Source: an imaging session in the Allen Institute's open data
# An idling neuron in charge of the water

A thirsty mouse was offered water for activating one neuron in its motor cortex. The chosen cell looked like an easy one to use, because it was active for about two thirds of the time while the mouse had nothing to do. Then the task began, and the neuron fell quiet apart from a few spells. After ten minutes it was back near its resting level, but almost only between trials, where its activity earned nothing and kept the next trial from starting.

The neuron turned out to belong to a small group that is active when the task lets up. Other cells in the same patch of cortex took over during trials and marked their stages in order. This session shows little lasting learning. It does show how strongly an upper-layer cortical neuron can be tied to one phase of a task, even when reward is offered for firing in another.

## The circuit and the task

Layer 2/3 of motor cortex combines input from sensory cortex, thalamus and other frontal areas, and excites the deeper neurons that carry commands to the brainstem and spinal cord. Its excitatory cells were imaged here 125 micrometres below the surface of primary motor cortex, in a six-month-old, head-fixed male mouse. They made the calcium indicator GCaMP6s, which brightens when a cell fires and fades over a second or more. Activity is given as brightness above the cell's quiet baseline, so 100% means twice as bright. Twenty-six hand-picked cells were followed through four minutes of rest and 28 minutes of task.

One of them, the conditioned neuron, drove a motorised spout. Each trial began with the spout withdrawing and a tone sounding. Whenever the neuron was more than about 40% above baseline, the spout stepped towards the mouth, faster for brighter signals. If it covered six millimetres within ten seconds, a lick released water. The next trial could not begin until the neuron had stayed below threshold for half a second. The mouse was rewarded on 43 of 67 trials.

Mice usually learn this task within tens of trials, and the conditioned neuron increases its activity more than its neighbours do (Daie and colleagues, 2026, bioRxiv preprint). This session had one addition: a blue light was triggered after every trial, for about a fifth as long as the previous trial and its pause had lasted (1 to 17 seconds, typically 2.5). The records call it photostimulation and list an earlier injection of an unnamed virus, so it may have acted on neurons, but they do not give its target or purpose.

## The conditioned neuron is mostly silent during trials

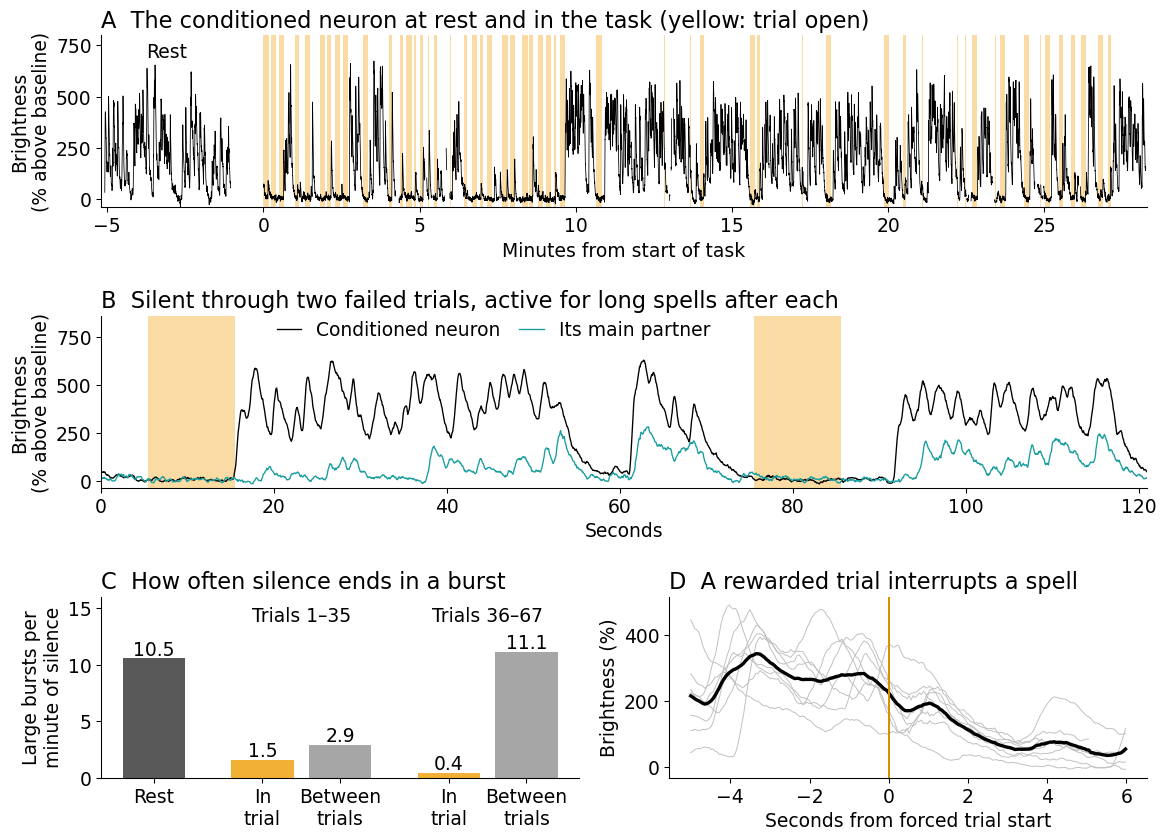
At rest the conditioned neuron was at least twice its baseline brightness for 69% of the time. While a trial was open, that figure was 4%.

The rules themselves produce some of this difference, since trials start when the cell is quiet and end soon after it fires. A fairer question is how soon a neuron that is already silent bursts again. Large bursts, which at least tripled its brightness, came 10.5 times per minute of silence at rest (from only six bursts) and 6.6 times between trials. During trials they came only 1.1 times (7 bursts in 391 seconds, against 25 in 227 seconds between trials). Counting every burst that doubled its brightness narrows the gap, to about three per minute in trials and seven between them.

Had the cell simply kept its resting habits, it would probably have done well. Its resting activity, played through the task's rules from each of its ten lulls, brought the spout in every time. Real trials that began in silence succeeded 22 times in 46.

Chance supplied a second test. Eight times the wait for silence was cut short, apparently by the experimenter, so that a trial began while the neuron was still active. All eight were rewarded, seven within a second. Within three to five seconds the neuron had fallen from 274% to 63% above baseline, whereas equally active moments left undisturbed were followed by 265%. The trial, or the drinking that followed, switched the cell off.

Suppression of this kind is known from other work. In whisker motor cortex, about half of layer 2/3 excitatory cells reduce their firing when a mouse starts to whisk, and only 3% increase it (Sreenivasan and colleagues, 2016, Neuron). Some deep motor cortex neurons also quieten during movement, because the slow voltage swings that fire them at rest disappear (Schiemann and colleagues, 2015, Cell Reports). A reasonable guess is that this mouse moved or braced itself when a trial began, and that the accompanying inhibition or loss of resting input silenced the very cell it needed.

## After ten minutes the neuron returns and jams the task

Through the first 35 trials the neuron had only four long spells at full strength. It made 1.5 large bursts per minute of silence during trials and 2.9 between them, a difference within chance. Then the two rates parted. From the 36th trial on, a boundary chosen by eye, the between-trial rate was 11.1, matching rest, while the rate within trials was 0.4. The share of time that the cell spent active rose from 21% to 63%, with no change in its baseline brightness.

Because a trial needed silence to start, these spells stalled the task. The neuron caused 22 stalls longer than five seconds, 18 of them in the later period. They lasted a median of 23 seconds and up to 76, and together filled 44% of the session. Rewards fell from 2.2 to 1.2 per minute. Thirteen of the 24 failed trials were followed by a large burst that came too late, a median of three seconds after the deadline.

The task and the cell probably formed a trap. A pause in events released the neuron, and the active neuron prolonged the pause. A stall also lengthened the next blue light, and with it the next pause. Longer pauses are not the whole story, since bursts became more frequent even in the first few seconds after a trial.

Why the trap closed at ten minutes is uncertain. The mouse may have grown less eager, though it still collected every reward, typically within a tenth of a second. Or reward may have strengthened the neuron's activity without teaching it when to fire. The blue light could have told the mouse that a trial was over, or had a slow effect of its own. It did not seem to drive the cell directly: between trials, large bursts came about six times per minute of silence whether it was on or off.

## A group of cells shares the idle state

Five other cells were also reliably brighter in stalls than in trials. They did not switch on together. One was active through much of the trials too, and was usually on before the conditioned neuron began. Three others became clearly active a median of nine to ten seconds after its first large burst, and only in some stalls. The idle state seems to deepen gradually, recruiting cells as it lasts.

This state partly resembled rest. The other 25 cells, without the conditioned neuron, distinguished stalls from open trials about 84% of the time in stretches of recording held back for testing. By the same standard, 92% of the rest period looked more like a stall than a trial, or about three quarters without the conditioned neuron's main partner, the cell that followed it most closely. Those two rose and fell together about equally at rest and in the task (correlations of 0.51 and 0.55), as did another pair in the group (0.76 and 0.74). The resemblance had limits, and some of it reflects only the quietness of cells that work during trials. Two of the five cells were barely more active at rest than in trials, and across all pairs of cells, coupling at rest predicted coupling in the task only weakly (correlation 0.24).

The body may have changed too. In 21 of the 22 stalls the microscope's coarse tracking put the brain about one micrometre from its position in the preceding trial, perhaps through a change of posture. That shift cannot explain the signal: at matching brain positions the conditioned neuron averaged 14 to 25% in trials and 254 to 279% in stalls. These cells may share an input related to stillness or low arousal, or to some repeated behaviour that the mouse performs when unoccupied. Without measurements of the face and limbs, “idle” describes the task's demands and not necessarily the animal.

## Faster rewards came from a head start

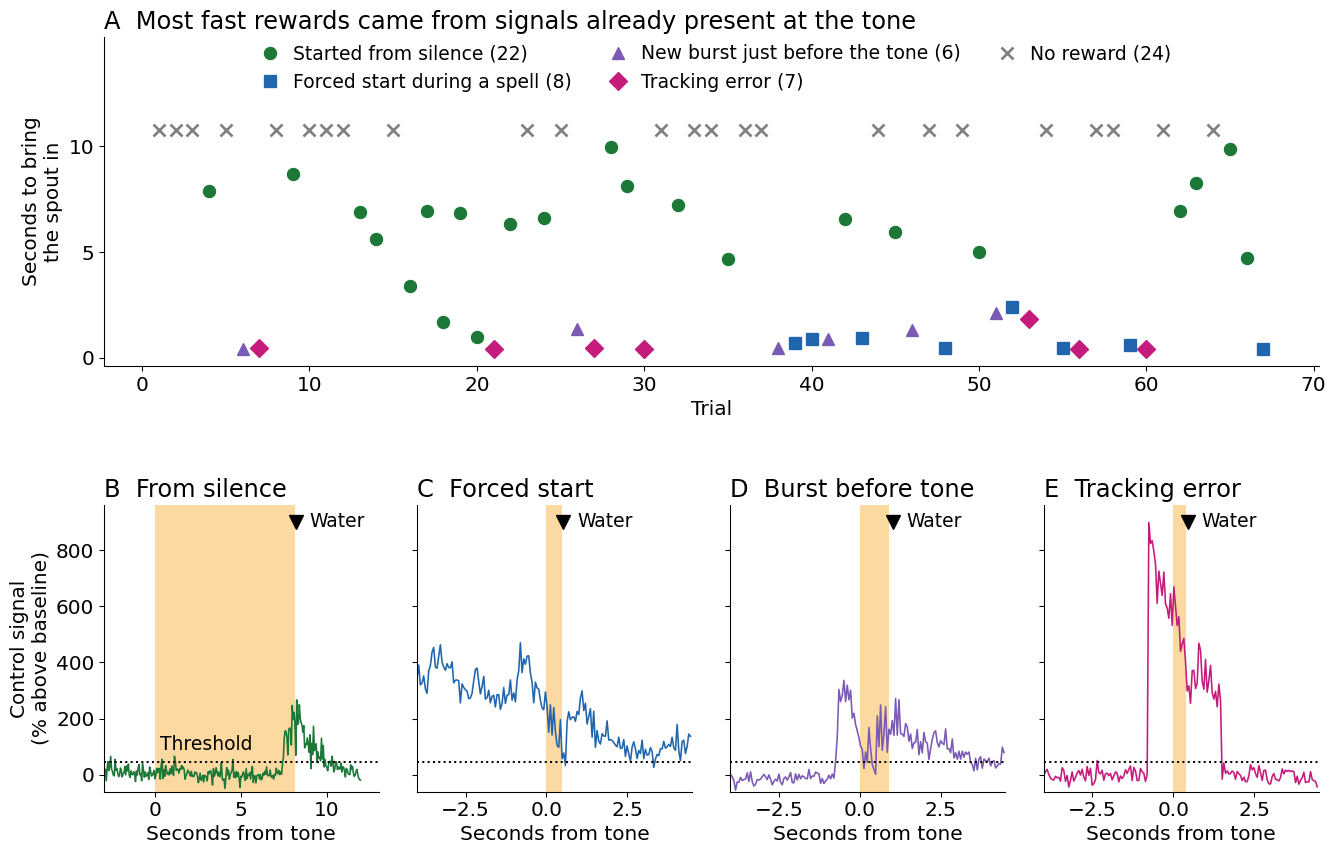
By the usual measures the mouse improved. Between the first 35 trials and the last 32, success rose from 60% to 69%, and the median time to bring the spout in dropped from 5.6 to 1.1 seconds.

Most of that gain came from activity already under way at the tone. It won 2 of the 21 early rewards and 12 of the 22 late ones. Eight of these 14 were the forced starts, without which late success was 58% and the median time 3.4 seconds. The other six were new bursts that began in the last second before the tone, after the neuron had met the demand for silence. That is about as many as its ordinary bursting between trials would supply.

When the neuron began from silence, it succeeded on 15 of 29 early trials and 7 of 17 late ones, and took about as long as before (6.9 and 6.6 seconds). Its mean activity on such trials showed no upward trend. There is one hint of early learning: only two of the first ten such trials succeeded, and then eight of the next nine. The spout had been made more sensitive at about the fourth trial, well before this run, but the run did not last.

Winning from silence took little activity. The neuron peaked at a median of about 150% above baseline, and three of these 22 wins had no clear burst at all, only small flickers across the threshold that added up to a reward. The clear winning bursts reached about 180%, against 330% for bursts that broke a silence between trials. They need not have had a different source. Water usually arrived within a second of their start and may have cut them short, and the main partner typically stayed low at the start of both kinds (medians of 15% and 20%).

## A stray signal won six of the rewards

The microscope tracked brain movement so as to keep its measuring window on the conditioned neuron. On 25 occasions, totalling 67 seconds, the tracking jumped by about 150 micrometres, always to nearly the same place. There the window found a very bright signal that rose and decayed like a neuron's calcium bursts. The likeliest explanation is that a second cell, when it fired hard, was mistaken for the first. These moments are left out of all the other activity measurements given here.

The intruder had its own place in the task. Every jump followed a rewarded trial, and 17 of the 25 began between 2.5 and 10 seconds after the water, a period that made up only 18% of the session. Six times its signal overlapped the start of the next trial and brought the spout in within half a second. A smaller tracking slip won a seventh reward.

One reward in six was therefore not earned by the conditioned neuron. Learning in this task is thought to depend on reward strengthening whatever activity came just before it. Here the water followed three different things: modest bursts within trials, activity that began before the tone, and what was probably another cell firing after drinking. Such mixed evidence may have made the right activity harder to find.

## Other cells mark each stage of the trial

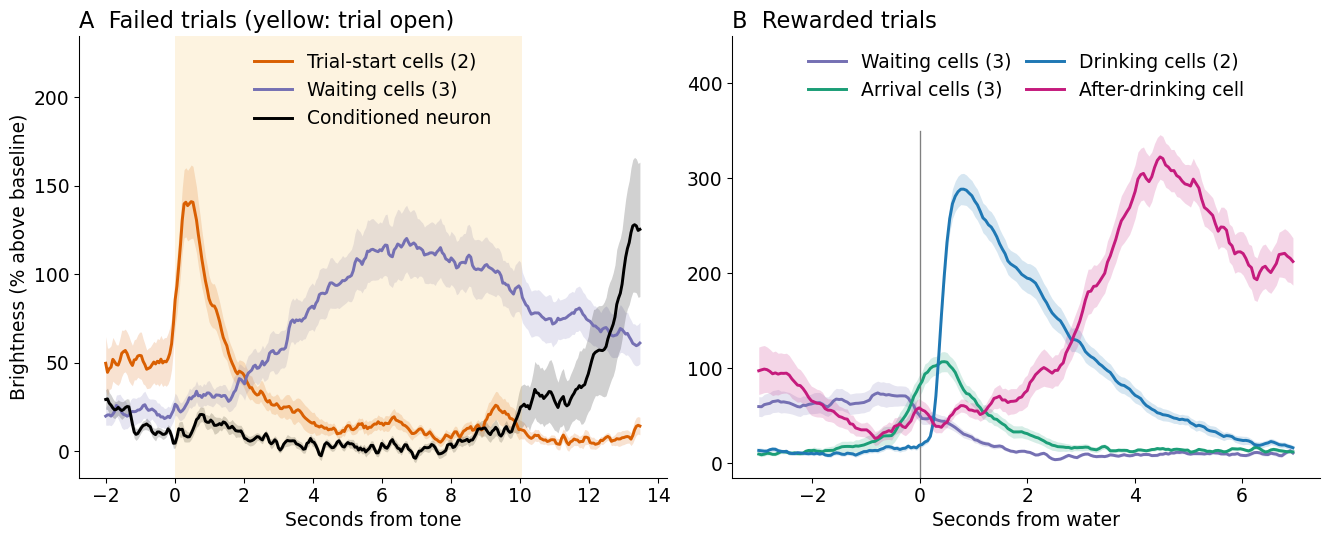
While the conditioned neuron was quiet, the circuit around it was busy. Four cells brightened as the trial opened, two of them strongly and within about a third of a second. Three waiting cells then climbed slowly, peaking six to seven seconds after the tone when the spout failed to come. As a group they rose on 23 of the 24 failed trials, and they fell when water arrived. They tended to be active when the conditioned neuron was not (correlations of −0.19 to −0.34). They could reflect the mouse's attempt, or simply a spout that is out of reach. Their activity did nothing to move it.

Three arrival cells rose within about 0.2 seconds either side of the first rewarded lick, each on about a third to three quarters of rewards. Two drinking cells followed, reaching half their peak at 0.37 and 0.58 seconds. These were very dependable, responding to 41 and 40 of the 42 measurable rewards with rises of about 330% and 135% of baseline, and they showed no clear weakening over the session. Seven short bouts of licking at a dry spout barely moved them (5% and 13%), and at rest they were almost silent. They probably follow water intake or sustained licking, since a few tongue contacts were not enough.

Drinking quietened more cells than it excited. Two seconds after the water, 12 of the 26 were reliably dimmer than just before it and four were brighter. Finally, one cell rose about three seconds after the reward and peaked at 4.5 seconds. The blue light had just come on, but the same light after failures did not excite it. Licking usually stopped at about the time it rose, although its onset did not follow the end of licking from trial to trial.

This sequence probably reflects a series of inputs from touch, posture and mouth movements, perhaps with local inhibition holding down the cells that are not being driven. A glow shared across the image cannot account for it, because cells moved in opposite directions at the same moment.

## The last outcome stays visible through a stall

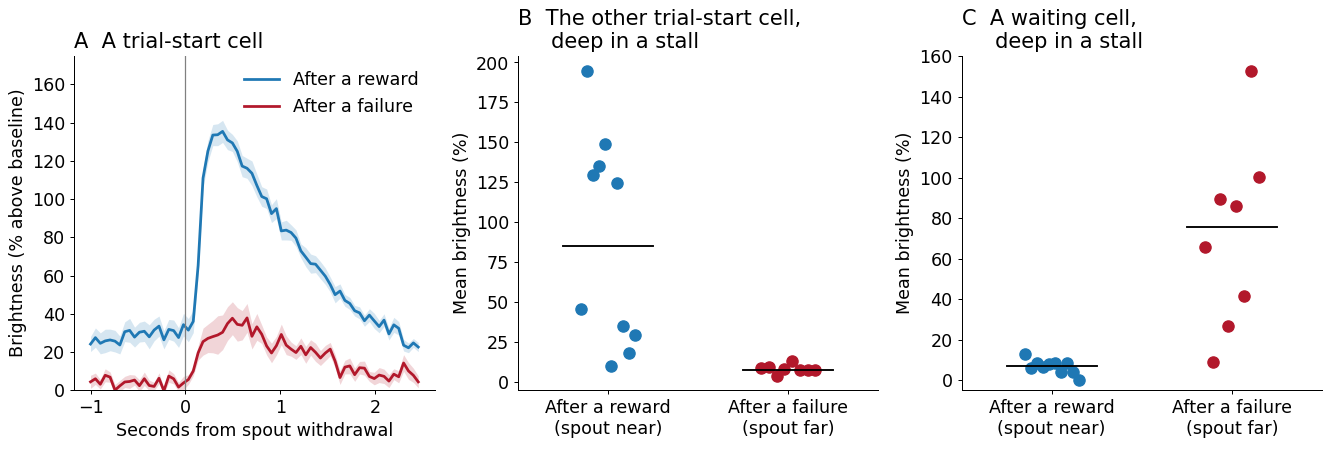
The two strong trial-start cells depended heavily on the previous trial. After a reward they rose by 89% and 115% of baseline, and after a failure by only 26% and 14%. The difference did not fade with time. When a stall separated the trials, the first cell still rose by 83% after a reward and 7% after a failure.

The stalls themselves also differed. Ten seconds and more into a stall, six of the 26 cells still distinguished the two outcomes. One trial-start cell ran at a median of 85% above baseline after rewards and 8% after failures. One waiting cell did the opposite, at 7% and 76%. The population identified the preceding outcome in 17 of 18 long stalls, each judged from the others. The conditioned neuron was similarly active after both.

This looks like a memory of success and failure, but there is a simpler explanation. After a reward the spout stayed at the mouth until the next trial, and after a failure it stayed out of reach, typically a third of the way in. In the published version of the task, a pole on the spout lets the whiskers sense its position. The faster trial-start cell began to rise about 0.1 seconds after the spout started to withdraw, at the tone or just before it. After failures its response also tended to be larger when the spout had come further, though that trend was marginal. These cells most likely report a nearby object and its sudden removal, or the movements the mouse makes towards it. The spout could hold the record of the last trial, with no need for the cortex to store it.

## What this session adds

These are 26 selected cells in one mouse on one day, so their proportions do not describe motor cortex as a whole, and the mechanisms proposed above were not tested. What the recording does show is a patch of layer 2/3 in which different cells are active during waiting, drinking and idleness, and in which part of the idle pattern from before the task returns when the task pauses. The conditioned neuron could fire vigorously for a minute at a time, yet 43 rewards did not move that activity into the ten seconds when it counted. How easily a neuron comes under voluntary control may depend less on how active it is than on whether it is active in the state an animal enters when it tries.

